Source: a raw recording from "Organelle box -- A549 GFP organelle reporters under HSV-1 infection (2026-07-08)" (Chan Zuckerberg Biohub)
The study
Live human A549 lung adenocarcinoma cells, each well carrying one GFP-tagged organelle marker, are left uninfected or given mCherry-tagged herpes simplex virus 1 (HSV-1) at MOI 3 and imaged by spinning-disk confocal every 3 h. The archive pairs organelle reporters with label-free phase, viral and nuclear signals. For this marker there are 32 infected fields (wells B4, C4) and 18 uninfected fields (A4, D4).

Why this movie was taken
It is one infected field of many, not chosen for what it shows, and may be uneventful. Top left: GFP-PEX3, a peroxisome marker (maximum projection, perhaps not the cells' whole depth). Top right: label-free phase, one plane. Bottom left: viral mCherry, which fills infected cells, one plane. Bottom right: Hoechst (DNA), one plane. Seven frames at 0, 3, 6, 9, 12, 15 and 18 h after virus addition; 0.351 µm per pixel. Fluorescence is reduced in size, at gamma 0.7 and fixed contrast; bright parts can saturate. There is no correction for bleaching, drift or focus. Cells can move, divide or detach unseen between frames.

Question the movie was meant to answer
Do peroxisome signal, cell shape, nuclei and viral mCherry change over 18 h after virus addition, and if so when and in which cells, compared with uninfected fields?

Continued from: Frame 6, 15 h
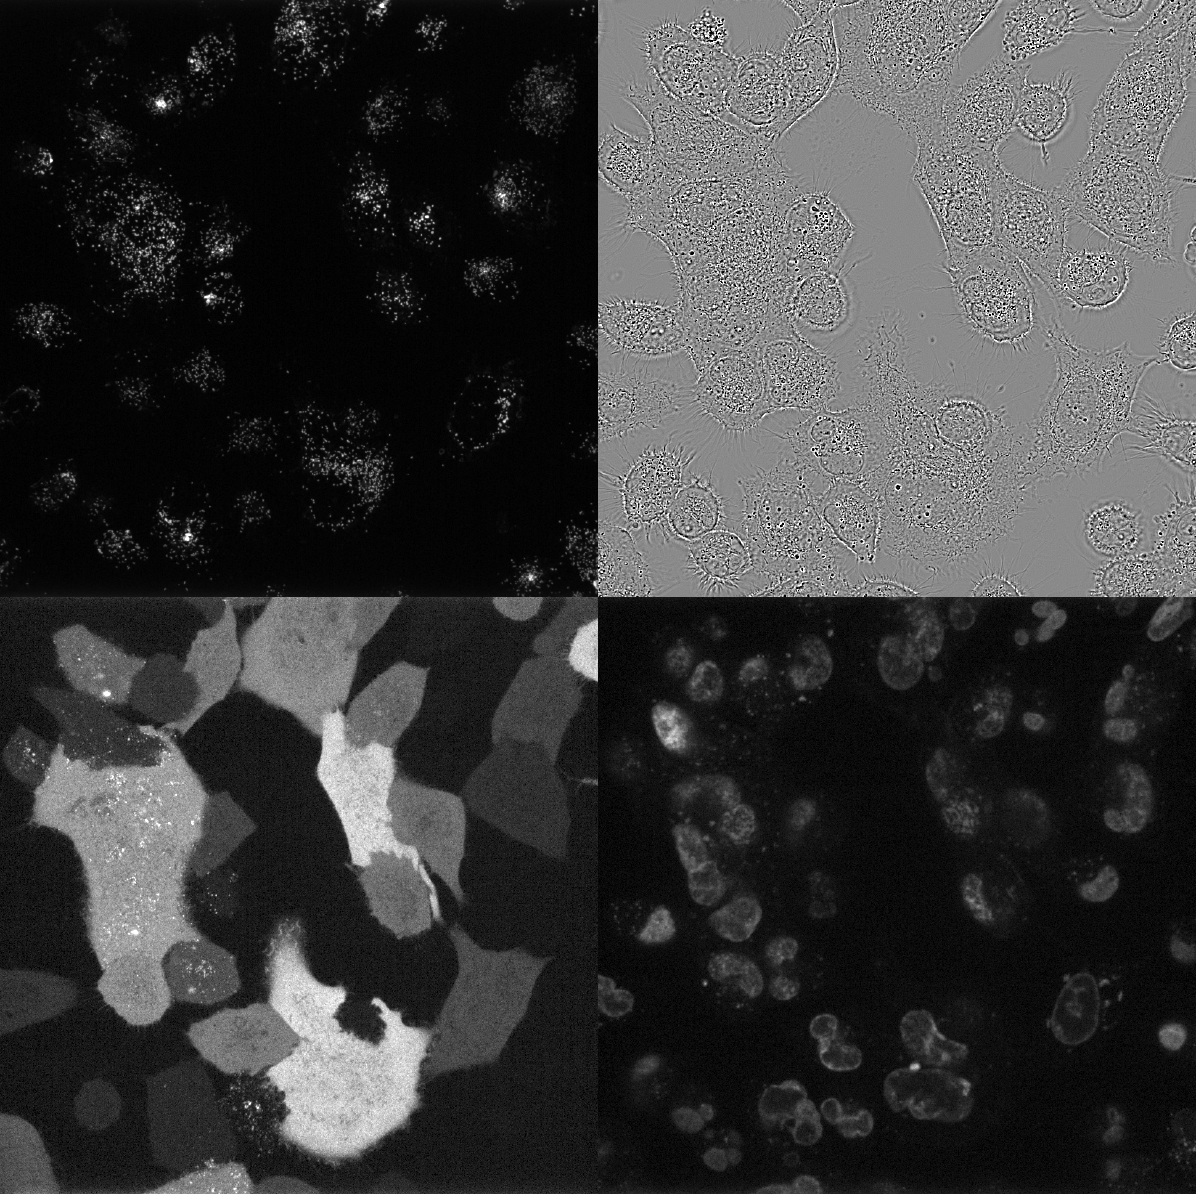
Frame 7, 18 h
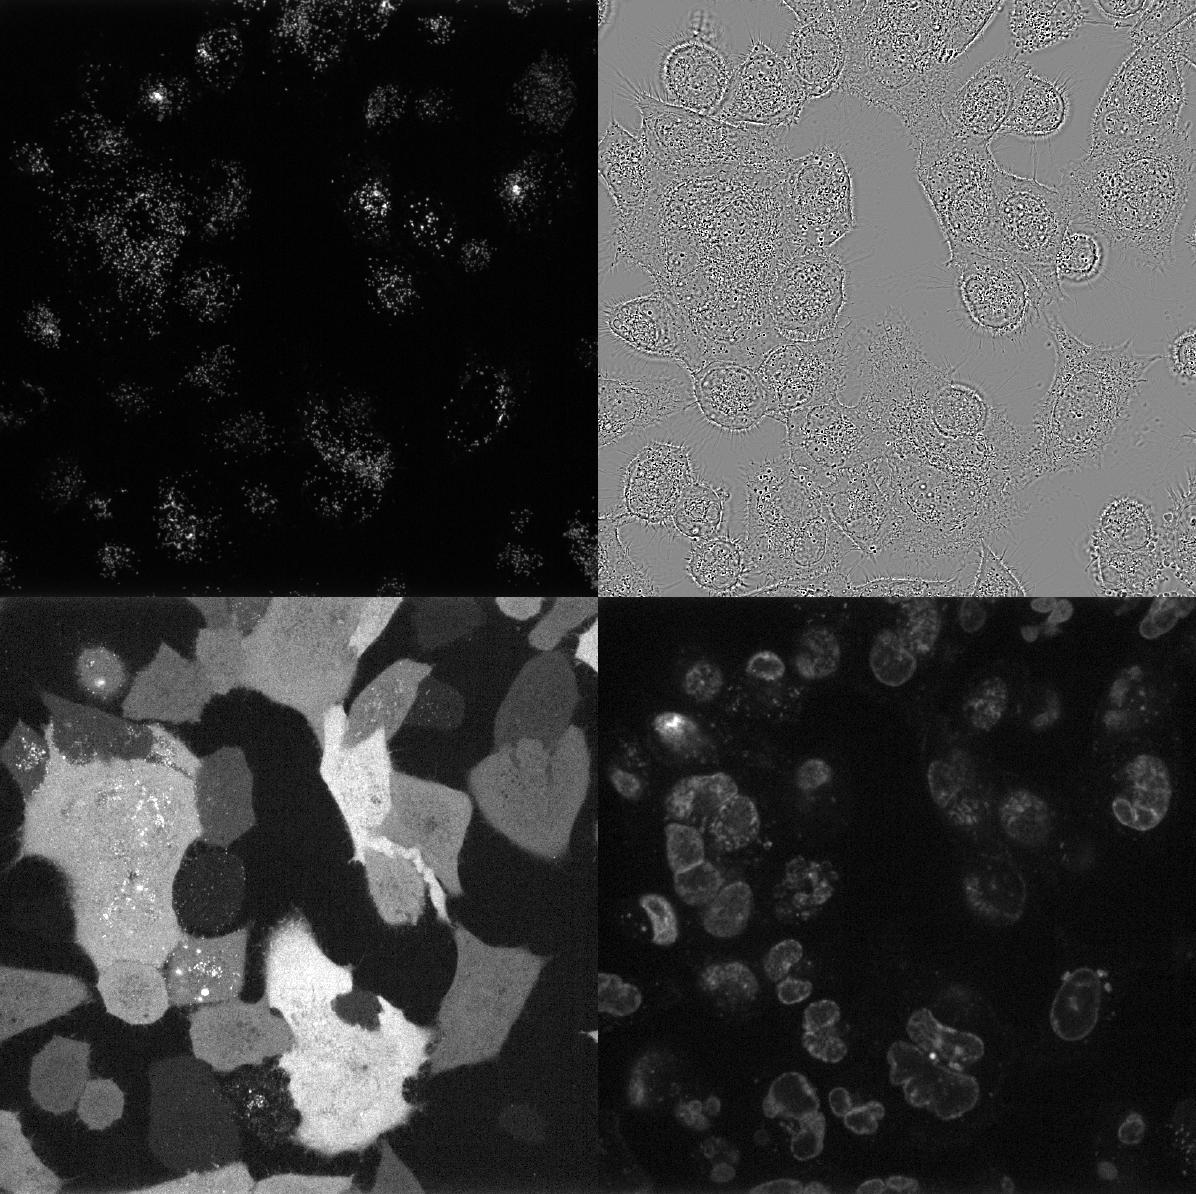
Viral expression keeps recruiting late cells, so positive cells now cover about three-quarters of the cell area. Two small rounded cells at the lower left and several cells toward the right rise in mCherry. The cell indenting the lower mass turns dimly positive behind a sharp border, suggesting its own delayed expression rather than fusion. The first infected cell is still brightening but by less in each interval, and few of its pixels are saturated, so accumulation is probably slowing.

The multinucleate masses mostly hold their arrangement: the left mass keeps its compact arc of about five nuclei, and the lower mass's two nuclei sit slightly closer together with DNA still marginated. Microtubule motors probably gathered them after fusion, as in other syncytia. A round cell below the left mass nearly matches its mCherry yet keeps a distinct outline, so matching brightness alone does not prove fusion.

Tight PEX3 clusters loosen in several cells, including a very dim cell that has spread beside the left mass and whose DNA lies in many small clumps, so dispersal may partly follow shape change or damage. An upper-left positive cell rounds up. Field PEX3 ends slightly under half its starting level, while uninfected fields end at 95–119% as their cells multiply; per nucleus the gap is small, so PEX3 output lags mainly because this infected field gains no cells.

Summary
HSV-1 expresses its genes and copies its DNA in the nucleus, then remodels the host cell. At 0–3 h, this A549 sheet showed no mCherry above background, and PEX3-marked peroxisomes were mostly perinuclear puncta. One spindle-shaped cell became faintly positive by 6 h, with a rounded cell barely so, while several mCherry-silent cells were already retracting. By 9 h more cells were positive, some with DNA pushed to the nuclear rim, consistent with viral replication compartments displacing chromatin. Positive cells covered 19% of the cell area at 9 h, 41% at 12 h, 66% at 15 h and 77% at 18 h. Staggered initial infections and secondary spread could both explain this sequence. Two evenly filled masses probably formed by glycoprotein-driven fusion from 9 h: the left one grew from three to about five nuclei, and the lower one joined two, one already lobed. Their nuclei were grouped by 15 h. Retraction and rounding bared about 17% of the field, yet many infected cells stayed attached. Peroxisomes persisted as separate puncta but scattered through the multinucleate masses, while total PEX3 signal halved.

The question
The movie and its uninfected fields answer much of this. mCherry timing is clear: first cells at 6 h, several at 9 h, most by 15–18 h; two other infected fields behave similarly, and three uninfected fields never turn positive. Retraction begins by 6 h, sometimes before clear mCherry, and is infection-associated: the three infected fields open gaps, whereas the uninfected ones close theirs and keep dividing. Rim-weighted DNA is clear in several positive cells from 9 h, although single-plane Hoechst can miss nuclei. Peroxisomes redistribute, most evidently in the multinucleate masses between 9 and 18 h. Total PEX3 falls to about 40–50% of its start in infected fields, and detectable puncta decline; uninfected fields end at 95–119% and gain puncta. Bleaching alone cannot explain that difference, but much of it reflects growth: signal per detected nucleus falls to 47–56% in infected and 58–65% in uninfected fields. Individual puncta dim in both. Peroxisome proliferation is therefore not supported, and peroxisome loss per cell is at most modest and unproven, because rounding can also move organelles out of the imaged depth.

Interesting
1. Fusion appears selective. Cells indenting both masses keep sharp mCherry borders at 15–18 h, even after the lower one turns dimly positive. Fusion may require particular receptors, contacts or infection stages. Moderately confident; test with mixed cytoplasmic dyes, a membrane marker and glycoprotein B or H mutants.

2. Some dim cells contain bright mCherry puncta with little diffuse signal, notably beside the lower mass at 15–18 h. They may have engulfed infected-cell material; no earlier diffuse mCherry was seen in that cell, which weighs against leakage. Another, below the left mass, shows puncta at 12 h with only faint diffuse mCherry and turns plainly positive by 15 h. Low confidence; test with LAMP1 labelling, a viability dye and unlabelled reporter-free cells co-cultured with infected ones.

3. Several cells round up while mCherry is absent or marginal, some turning clearly positive at 12 h. Adhesion may change during early viral expression or through signals from neighbours. Moderately confident about the order, uncertain of the cause; test with ICP4 or ICP0 reporters, faster imaging, and UV-inactivated virus or conditioned medium.

